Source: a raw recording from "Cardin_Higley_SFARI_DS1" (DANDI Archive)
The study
MeCP2 regulates gene expression; its loss causes Rett syndrome and its excess MECP2 duplication syndrome. The collection compares large-scale neocortical activity in awake, head-fixed control, MeCP2 knock-down and MeCP2 overexpression mice.

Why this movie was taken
It is one of many recordings, not chosen for its content; it may be uneventful. Female mouse 114, CRISPR MeCP2 knock-down. Dorsal neocortex, both hemispheres from above; the view may be rotated or mirrored. Left: fluorescence of the calcium indicator GCaMP (470 nm excitation), brighter with pooled neural activity, blood-flow corrected by the authors. Right: dF/F against each pixel's clip mean, black -4.4%, white +4.1%, so grey levels are relative to this clip only. Clip 0 to 59.7 s, 200 frames, about 0.3 s apart, each averaging 3 raw frames (10 Hz). Each pixel pools many cells; every 4th line was used, smoothed and enlarged. No motion or bleaching correction was added. Midline and rear-vein changes are likely residual blood signal; mottling is noise. Spatial scale not recorded. No stimulus is listed. In 2 s means, the wheel ran at about 0-6 s and 10-44 s (up to 51 cm/s), and was near 0 at 6-10 s and from 44 s. Face movement was highest at 6-10 s (73-92), mostly 35-50 otherwise until 44 s, then about 20.

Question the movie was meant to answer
How does fluorescence vary across the dorsal cortex over this minute, and does any change accompany running, stillness or face movement?

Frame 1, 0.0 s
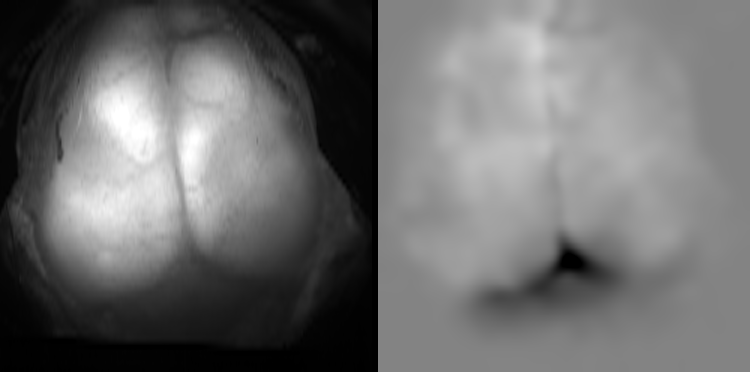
The dorsal neocortex of an awake mouse is seen here through both hemispheres, separated by the midline and its large draining vein, with frontal and motor areas probably at the narrower end and visual areas toward the rear veins. When cortical neurons fire, calcium enters through voltage-gated channels and binds GCaMP, which brightens and then fades over a few hundred milliseconds or more. Each pixel therefore sums many cell bodies, dendrites and axons. The bright patches in the raw view mostly reflect expression and optics, so activity must be read from dF/F. Locomotion and facial movement normally accompany arousal, when acetylcholine, noradrenaline and thalamic input shift cortical activity. The recording can show how this knock-down cortex varies with behaviour, but one animal cannot reveal what MeCP2 loss changes.

The mouse is running now, and both hemispheres sit modestly above their clip mean, with slightly higher signal in frontal cortex near the midline. This broad, fairly symmetrical elevation fits an aroused cortex, though slow bleaching or imperfect blood correction could also raise the start of the clip. The strong dip where the rear veins meet probably reflects blood volume in the sinuses rather than silenced neurons.

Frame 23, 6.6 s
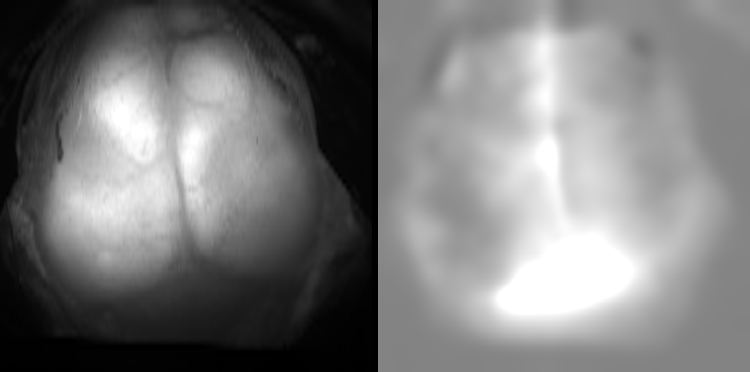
The large veins dominate the signal even before the mouse stops. During the first run the rear sinuses climb from the bottom of the scale at 0.9 s to off the top at 1.5 s, drop back within 0.3 s, surge again at 2.7-3.0 s and are dark by 5.1 s. As the wheel stops and face movement jumps, they build from near their mean at 5.4 s to off the top by 6.6 s, and the midline vein brightens with them. These swings follow the vessels, so they are probably changes in venous blood volume or pressure, perhaps driven by postural effort or grooming, that the correction did not remove. The milder rise in the adjacent medial cortex could be neural or spillover, and lateral areas change less.

During the run, cortical activity was not held steadily high. Medial patches in both hemispheres stood out at 1.2 s, and posterior, probably visual, cortex rose at 2.1 s on one side and 3.3 s on both, before most of the cortex fell slightly below its mean at 4.5-5.1 s. Running alone therefore does not explain the initial elevation.

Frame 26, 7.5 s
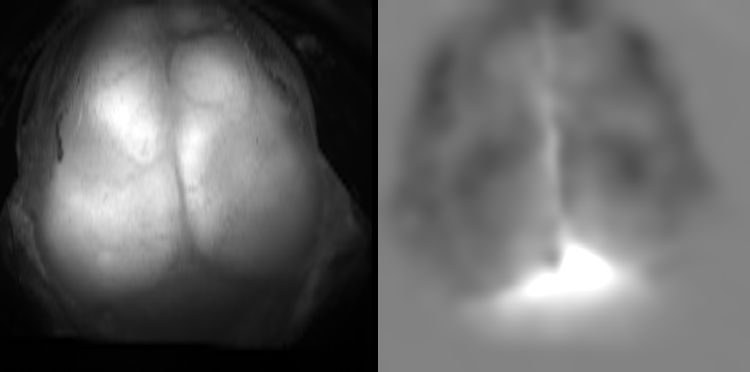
Both hemispheres fall from about 1.5% above their clip mean at 6.6 s to 0.9% below it at 7.5 s, roughly a second after the wheel stops and while face movement is strong. At 6.9 s the medial cortex behind the midpoint of each hemisphere is still bright, probably retrosplenial and medial parietal areas. By 7.5 s most of the cortex is low. Matching central patches on both sides, probably limb and trunk somatosensory cortex, have switched from brighter to darker than their surroundings.

The cortical fall begins before the veins change: it is well under way at 7.2 s, when the rear sinuses and midline vein are still at their peak. They fade only in the next step, leaving the sinuses bright and the midline vein near its mean. Loss of running-related sensory drive, seen as calcium clears and GCaMP dims, is therefore plausible; in other mice somatosensory cortex was the area most activated during steady walking [PMC10120783]. Blood volume or movement could still add to the 7.5 s step, especially at the dark frontal and lateral margins.

High face movement does not hold this cortex in a raised state. Because behaviour is known only as 2 s means, the drop cannot be tied to a particular facial movement.

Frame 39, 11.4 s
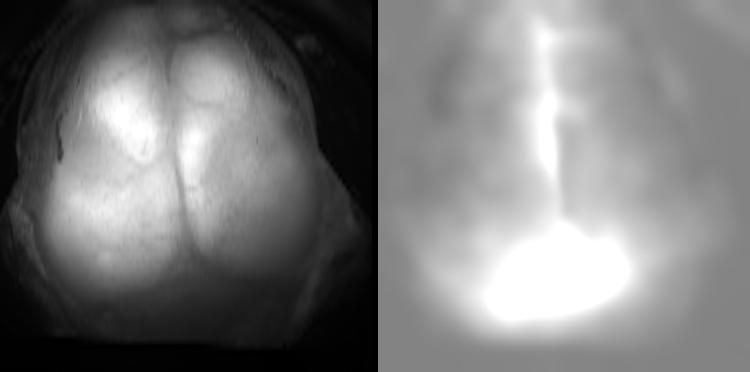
The cortex sinks further while the mouse stands still with strong face movement, then regains about half of the loss before running resumes. The paired central patches, probably somatosensory, are darkest relative to their surroundings at about 7.8-8.1 s. The cortex bottoms out near 1.8% below its mean at 8.4 s, and both lateral margins stay low through 8.7 s. The rear sinuses remain off the top of the scale meanwhile and the midline vein sits near its mean, so spread of the large-vein signal cannot explain the drop. A shared fall in firing is plausible, although capillary blood volume could still contribute. By 9.3 s the loss is about half regained, with the wheel still at rest, and the paired patches no longer stand out by 9.6 s. Facial movement or preparation to run may be lifting arousal. Recovery pauses by 10.2 s.

Between 10.2 and 10.8 s, posterior and medial cortex rises on both sides, probably visual and retrosplenial areas, while frontolateral cortex still lags. By 11.4 s most of the cortex is near or above its mean. The timing fits arousal and visual drive at running onset near 10 s, but the 2 s behaviour means cannot show which came first. The sinuses and midline vein brighten and broaden too, so the signal beside them is partly vascular or spillover.

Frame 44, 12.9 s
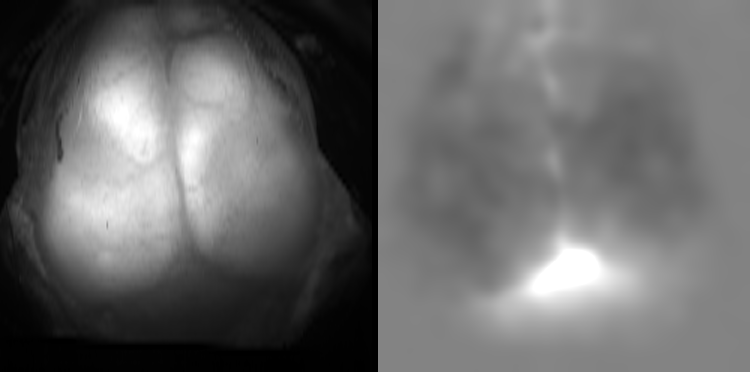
The cortical rise that accompanied renewed running does not last. By 12.0 s, both hemispheres have dropped slightly below their clip mean although the mouse is still running. The fall runs from 11.4 to 12.0 s, pauses near 12.3-12.6 s, and deepens again by 12.9 s. Frontolateral cortex of one hemisphere darkens first, at 12.0-12.3 s. By 12.9 s the low signal covers much of the lateral and parietal cortex on both sides, while frontal cortex near the midline stays closer to its mean. At about 0.7% below the mean, this low is less than half as deep as the one after the stop.

A brief burst of firing at running onset, followed by lower activity as calcium is pumped out and GCaMP releases it, could produce this. However, the midline vein fades and the bright sinus area shrinks in the same steps, whereas the earlier cortical fall had begun while the veins were at their peak. The paired central patches also do not darken strongly against their surroundings this time. A shared change in blood volume is therefore a stronger alternative here, and the preceding rise may also have been partly vascular.

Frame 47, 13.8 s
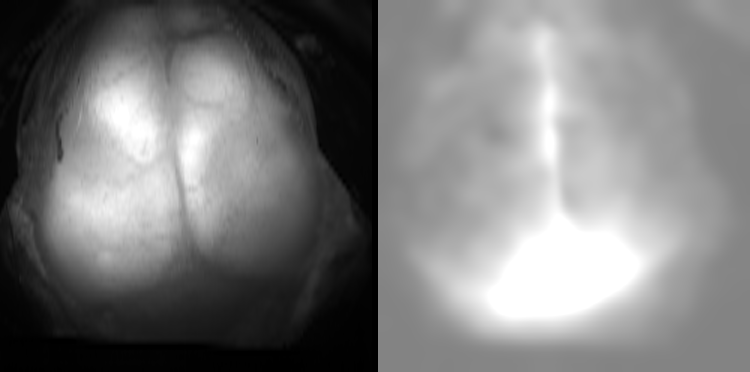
Cortical signal recovers across both hemispheres while the mouse keeps running, and it does so before the rear sinuses surge. The low lateral and parietal cortex is already less dark at 13.2 s and modestly above its clip mean by 13.5 s. Over those same steps the sinus junction dims and the posterior midline vein shows a small dip at 13.5 s. The anterior midline vein and one transverse branch, however, brighten together with the cortex. The rear junction therefore does not drive the recovery, but a blood-volume change shared with the front of the brain could. Renewed firing across both hemispheres is equally plausible.

Between 13.5 and 13.8 s, the rear sinuses and midline vein jump to the top of the scale, as at 6.6 s, while most of the cortex gains much less. Vessel dilation driven by local neurons usually builds over a second or more, so this step is more likely a venous pressure change or brain movement, perhaps from a postural effort. The brightening of posterior cortex beside the sinuses is probably spillover, not visual activity.

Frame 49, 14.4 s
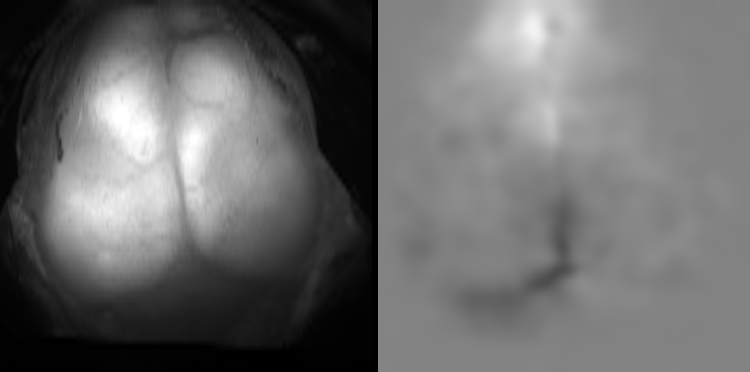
The venous surge collapses within 0.6 s while the mouse keeps running, so it was a brief pulse, not a lasting dilation. The rear sinuses are off the top of the scale at 13.8 s and shrink to a small bright core at their junction by 14.1 s. By 14.4 s the junction, one transverse branch and the posterior midline vein are below their mean. Such a fast reversal fits a venous pressure pulse or brief brain displacement. Because blood correction can over- or undercompensate, the sign cannot show whether the veins filled or emptied.

Posterior cortex beside the sinuses loses its brightening in step, supporting spillover over visual firing. Elsewhere, most of the cortex settles from modestly above its mean to close to it, so the recovery at 13.5 s was not sustained.

The most anterior midline brightens and broadens by 14.4 s as the rear darkens. This opposition could reflect tilt or blood shifting between anterior and posterior veins; medial frontal activity is possible but not separable here.

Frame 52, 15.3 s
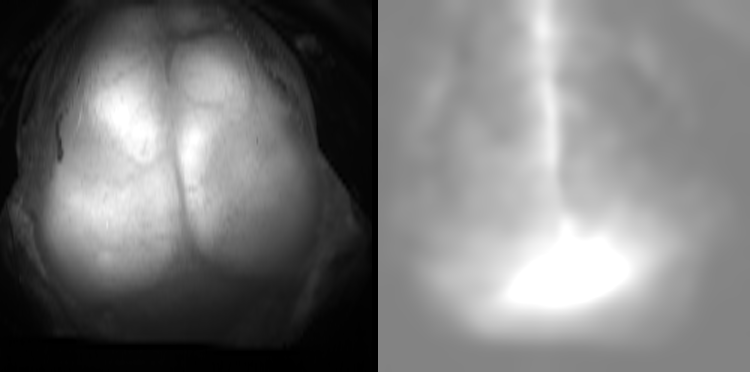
A second venous surge arrives about 1.5 s after the last while the mouse keeps running, and the cortex between the two shows little activity of its own. The dark sinus and posterior midline vein fade toward their mean at 14.7 s, and the sinus junction is only slightly bright at 15.0 s. By 15.3 s the sinuses are off the top of the scale and the midline vein is bright along most of its length. Anterior and posterior veins now brighten together, so a simple shift of blood between them does not explain this pulse. Repeated postural effort or brain movement is probable. A single stride, suggested earlier, is less likely, because strides normally repeat several times a second.

The broad anterior brightening shrinks by 15.0 s to a narrow midline strip, so any medial frontal firing did not persist. Most of the cortex dips slightly below its mean at 14.7-15.0 s, then rises modestly with the surge, most strongly beside the sinuses. That gradient favours vascular spillover, although weak cortical firing could be hidden beneath it.

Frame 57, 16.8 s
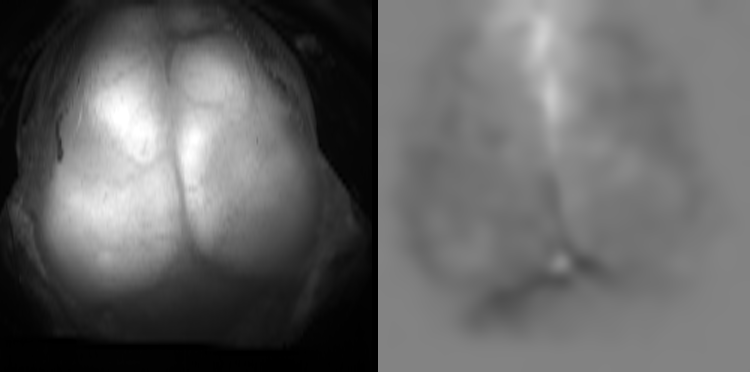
The venous surge holds for about a second while the mouse runs, then reverses abruptly, and the cortex largely follows it. The rear sinuses stay off the top of the scale from 15.3 to 16.2 s, shrink sharply by 16.5 s, and their branches and the posterior midline vein are below their mean by 16.8 s.

Both hemispheres brighten modestly out to their lateral areas by 15.9-16.2 s, so spillover beside the sinuses, favoured earlier, cannot explain the whole rise. Widespread firing during arousal is possible. However, most of the cortex drops in the same 0.3 s step as the veins and is slightly below its mean by 16.8 s, which favours a shared blood-volume change or brain movement.

The anterior midline stays bright as the rear darkens, as at 14.4 s. This opposition has now followed two surges, so it is probably a mechanical or venous rebound rather than separate medial frontal firing.

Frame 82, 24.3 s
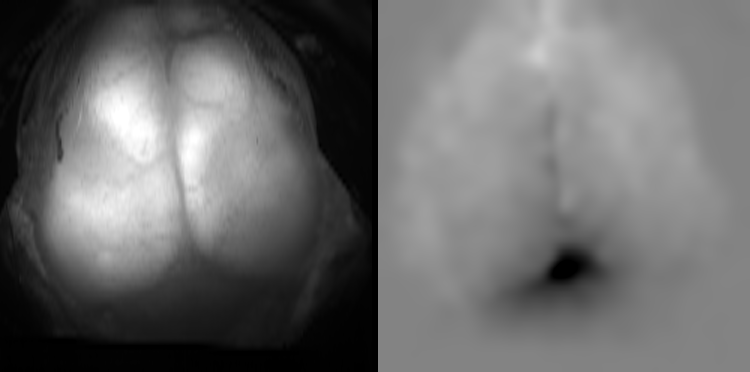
Both hemispheres rise and fall repeatedly while the mouse keeps running, and the midline vein swings with them. Most of the cortex peaks modestly above its clip mean at 17.7, 20.7, 22.2 and 24.3 s, and is below it at 18.9, 19.8, 21.3 and 23.7 s. The largest swing involves cortex and veins together: at 19.8 s the rear sinuses fall off the bottom of the scale, the midline vein darkens along most of its length and cortex is about 0.8% low. By 20.4-20.7 s all three are above their means, and by 21.3 s the cortex and rear veins are low again while the anterior midline is near its mean. A reversal this fast and widespread favours a blood-volume or pressure change.

The rear sinuses do not set the cortical level, though, because they are dark at 17.7, 22.2 and 24.3 s while cortex is raised. Fluctuating neural drive during sustained running is therefore possible, but capillary blood varying with the midline vein explains the swings at least as well. By 24.3 s the elevation is broad and fairly symmetrical, clearest in frontolateral cortex, probably motor and somatosensory.

The anterior midline stays bright for about three seconds while the rear sinuses are dark, longer than a brief mechanical rebound, then dips at 19.8 s and again at 23.1-23.7 s. A slower vascular change is likely, with medial frontal firing still not separable.

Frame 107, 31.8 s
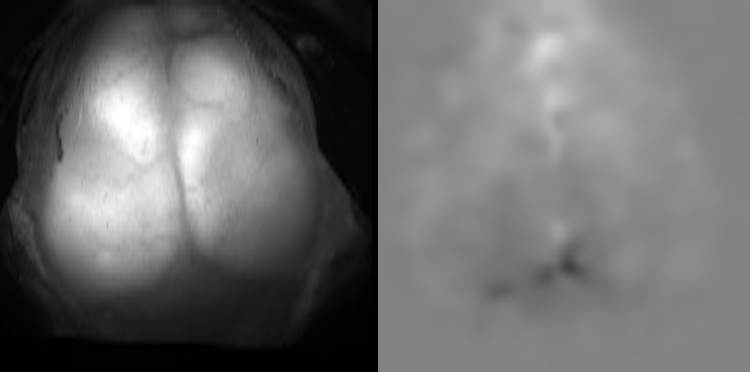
Cortical signal keeps swinging in both hemispheres while the mouse runs, so sustained locomotion does not hold this cortex in one state. The elevation of 24.3 s lapses by 25.2 s, then returns with peaks about 1% above the mean at 25.8, 27.3, 29.7 and 31.5 s, roughly every two seconds. The deepest low comes between, about 1% below the mean across both hemispheres at 28.5 s.

The midline vein brightens and dims in step with nearly all of these swings, so a blood-volume change shared by vein and cortex is at least as likely as a shared rhythm of firing. The rear sinuses follow less closely: they are dark while cortex is raised at 25.8-26.4 s and still below their mean at 28.5 s, so spillover from them cannot explain the swings. At 29.4 s cortex, midline vein and sinus junction are all bright, and all are dimmer by 30.3-30.6 s. Adjacent light and dark spots at the junction at 30.6 s suggest slight displacement. Breathing or stride rhythms too fast for this frame rate could also appear as slower swings.

By 31.8 s, frontal and central cortex is modestly raised while the posterior medial cortex and sinuses are lower. The anterior midline dims at the cortical lows but usually stays above its own mean, so it is probably venous, with medial frontal firing still inseparable.

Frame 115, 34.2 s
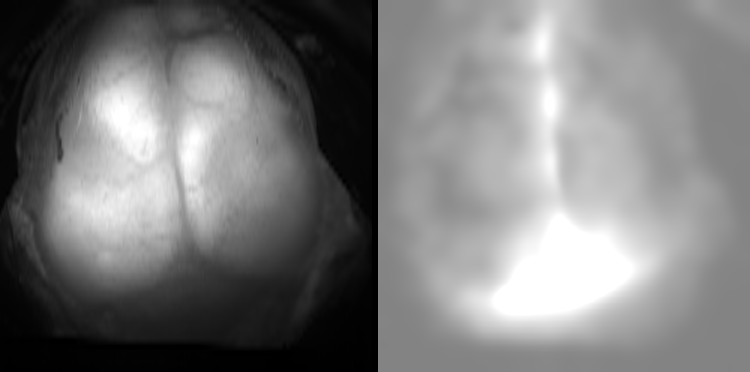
The large veins swing from one extreme to the other while the mouse runs, and cortical activity shows only a modest change of its own. The rear sinuses fall off the bottom of the scale at 32.1 s, recover to a small bright junction by 33.0 s, dip at 33.3 s, then surge off the top by 33.9 s and spread further by 34.2 s. Reversals within 0.3-0.6 s are faster than local neurovascular dilation usually builds, so venous pressure or brain movement remains more likely. A similar surge came at 6.6 s around stopping, so these pulses are not specific to running.

Both hemispheres rise modestly at 33.0 s and remain raised in parietal areas at 33.3 s as the junction darkens. That brief separation leaves room for shared firing. By 34.2 s, central cortex is raised on both sides but frontolateral cortex is patchy and closer to its mean, so the cortex does not scale with the surge. Brightening beside the sinuses is probably spillover, and the midline, now bright along its length, is probably venous.

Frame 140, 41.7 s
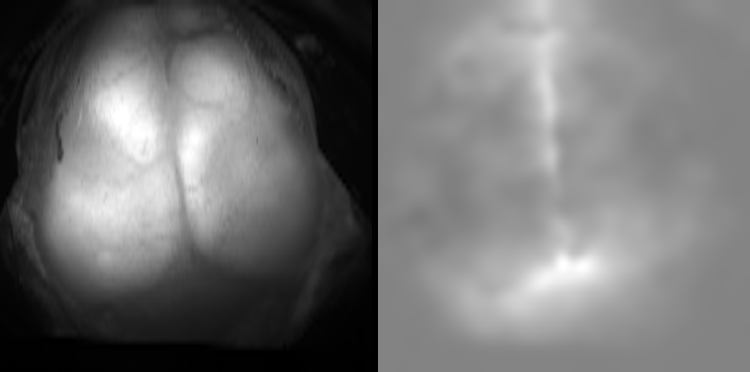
Cortical signal stays above its clip mean in both hemispheres throughout this stretch of running, without the repeated dips below the mean seen earlier. It peaks about 1.6% above the mean at 34.5 s, together with the midline vein and sinus surge, settles to about 0.4% by 36.0-36.3 s, rises to 1.1% at 38.1 s and is about 0.5% at 41.7 s. Only small lateral and parietal patches reach their mean by then. Sustained arousal and sensory drive during running are plausible. The rear veins stay raised for the same seconds, however, so a shared shift in blood volume could lift the whole baseline.

The sinus surge shrinks to a bright core at the junction by 35.4 s, returns almost as strongly at 36.6-37.2 s, and is weaker near 40.5 s. The sinuses never fall to the dark extreme of 24-32 s, which suggests that a slower rise in venous signal underlies the pulses. Repeated postural effort remains a plausible cause of the pulses, and the dark spot just ahead of the bright junction at 37.8 s could reflect slight displacement.

The cortex follows these pulses only loosely. It is weakly raised during the 37.2 s pulse, and its mild, broad elevation at 37.8-39.3 s comes after the sinuses shrink, so part of it may be shared firing. The anterior midline dips at 36.9-37.5 s while the sinuses are bright, so the veins do not act as one either.

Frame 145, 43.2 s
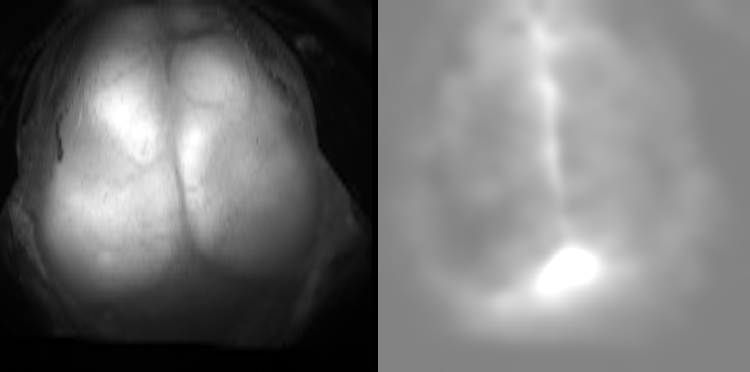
Both hemispheres rise modestly in the last seconds of running and then begin to ease, while the sinus junction keeps brightening. Most of the cortex goes from about 0.5% above its clip mean at 42.0 s to 1.2% above it by 42.6-42.9 s, including frontal cortex and both lateral margins. By 43.2 s, posterior cortex of one hemisphere is again near its mean. Because the junction is larger and brighter at that moment, the cortex is not simply following the rear veins, so weak shared firing is possible. The raised rim along both lateral edges could equally come from slight brain movement or surface blood.

The junction builds over about 1.2 s to the top of the scale, reversing the earlier trend toward smaller peaks. This slower growth, concentrated at the junction more than along its branches, is compatible with a gradual change in venous volume, unlike the abrupt earlier pulses. The posterior midline vein fills in only after its anterior part brightens. Stopping near 44 s cannot be timed closely enough to link it to this change.

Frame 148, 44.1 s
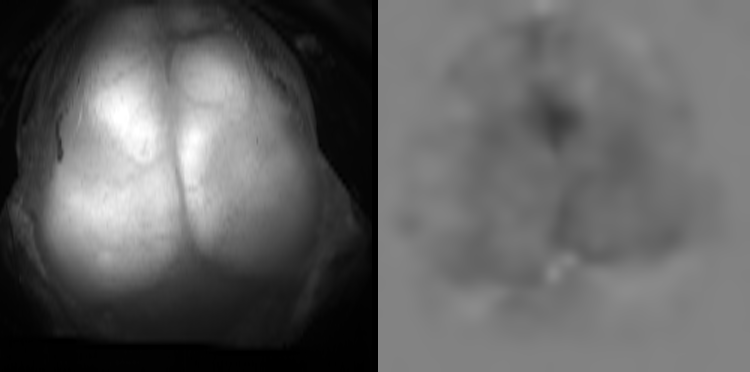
Both hemispheres fall below their clip mean at about the time the mouse stops running, largely in the same steps as the large veins collapse. Cortex drops from about 0.9% above its mean at 43.2 s to 0.2% at 43.5 s, just as the sinus junction shrinks sharply. It reaches its mean at 43.8 s although the junction regains a small core, and is 0.7% below it at 44.1 s when the junction has nearly gone. The anterior midline vein dims through all three steps, ending in a dark patch toward the front. A venous pressure release or brain movement as the gait changes probably explains the fast venous steps.

Posterior lateral cortex is already slightly low on both sides at 43.8 s, while the junction is bright, which leaves room for an early fall in firing as locomotor arousal wanes. By 44.1 s the central cortex of both hemispheres, probably limb and trunk somatosensory, begins to darken more than its surroundings, as it did after the first stop. Lost sensory drive from the limbs is a plausible cause. Paired dark and light edges along the rear cortical margin suggest slight displacement too, and the order relative to stopping remains unresolved.

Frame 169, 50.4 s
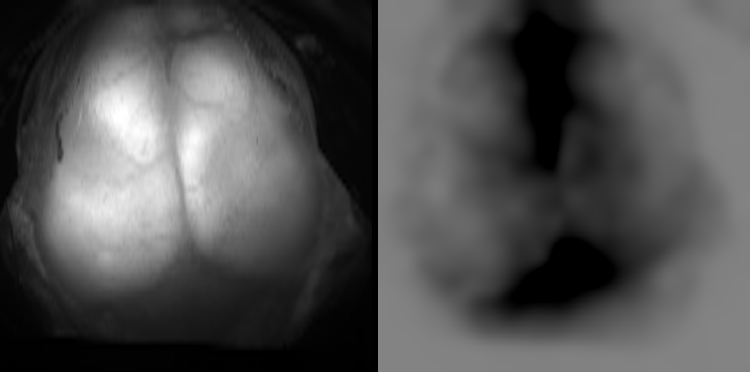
With the mouse still and its face quieter, the cortex and large veins enter a lower state, and central cortex gets there before the rear sinuses. Paired central patches, probably limb and trunk sensorimotor cortex, are about 1% darker than their surroundings by 44.4-44.7 s, while the rear sinuses are still near their mean and the anterior midline vein has only begun to darken. The same patches darkened at 7.5-8.1 s, when the sinuses were bright, so their fall does not depend on sinus state and fits reduced running-related firing.

By 45.0 s parts of the anterior midline vein and sinus junction are off the bottom of the scale, and both dark areas broaden through 50.4 s, most markedly after 48.3 s. In other mice, most dural vessels narrowed during locomotion [PMC4181491], and haemoglobin fell in large draining veins at its onset [PMC11931294]. Venous refilling at rest, absorbing more light, could explain this sustained change, though the correction leaves the sign uncertain. Stillness alone does not set the venous state, since the sinuses were bright in the earlier pause and dark during much of the run.

Most of the cortex settles about 1% below its mean at 45-46 s, partly recovers at 46.8 s and 48.0-48.3 s, with lateral cortex close to its mean, then falls to 1.8% below by 50.4 s. Nearly all cortex is then low, darkest beside the veins, so blood probably contributes.

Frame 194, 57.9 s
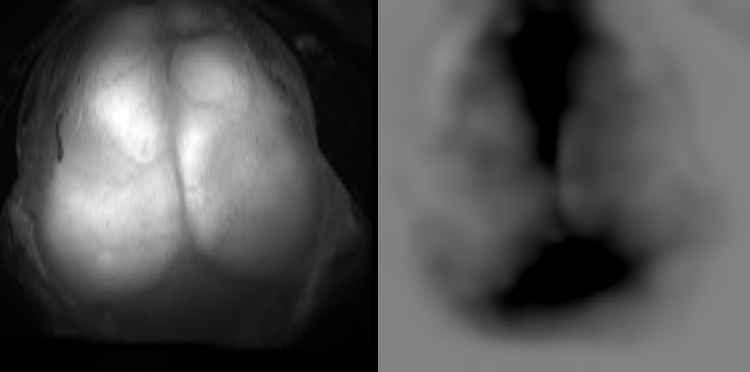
The still mouse's cortex stays in its lower state, but that state fluctuates and does not keep deepening steadily. Lateral cortex recovers close to its clip mean at 51.6 s and again at 52.8 s, with a low between them at about 52.5 s. Frontal cortex is dimmest at 52.2, 53.4 and 54.0 s. Most of the cortex recovers by 55.5 s, although medial frontal cortex stays low, and both hemispheres reach their lowest level, about 2% below the mean, at 56.7 s before partly recovering by 57.9 s.

The rear sinuses largely share these swings: their dark area is smallest at 55.2-55.5 s, when the cortex is near its best, and largest at 56.7 s, when the cortex is lowest. Shared blood volume is therefore a strong explanation, perhaps spontaneous vessel-diameter changes at rest. The anterior midline, however, is broadly dark at 55.5 s as the sinuses recover, so the veins do not change uniformly.

Medial and central cortex remains lower than lateral cortex throughout. Reduced firing at low arousal could contribute, but slow bleaching and residual blood signal could too.

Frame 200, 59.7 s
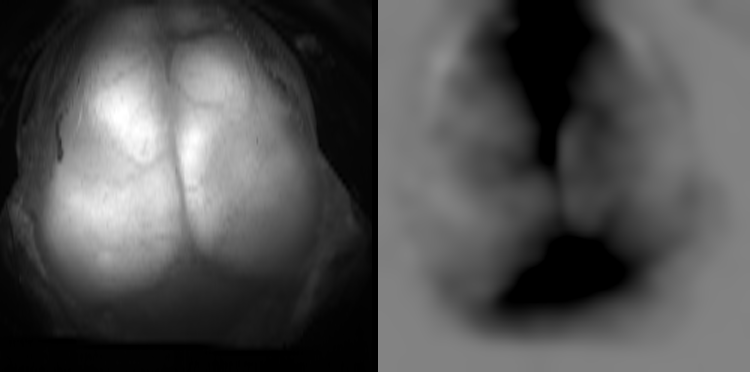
The still mouse's cortex goes through one more brief recovery and decline within its lower state. Both hemispheres brighten by 58.2 s, with lateral areas near their clip mean through 58.8 s. Medial and central cortex, probably sensorimotor, then darkens on both sides from 59.4 to 59.7 s. A shared rise and fall in firing at rest is possible. The dark sinus area also shrinks slightly to 59.1 s and regrows by 59.7 s, so shared blood changes are an equally good explanation.

Over the minute, the clearest behavioural association is that cortex falls after each stop. It averages about 1.2% below its clip mean at 7.5-10.5 s and from 45 s on, against roughly 0.5% above it during running. The rear sinuses were bright and the face very active in the first pause, and both were low in the second, so neither sinus level nor face movement alone accounts for the cortical fall. The first fall partly reversed before running resumed, whereas the second lasted. Its onset within about a second near 44 s argues against bleaching as the main cause, though bleaching may add to it. Lower locomotor drive and arousal probably contribute, but residual blood signal prevents a firm neural estimate.

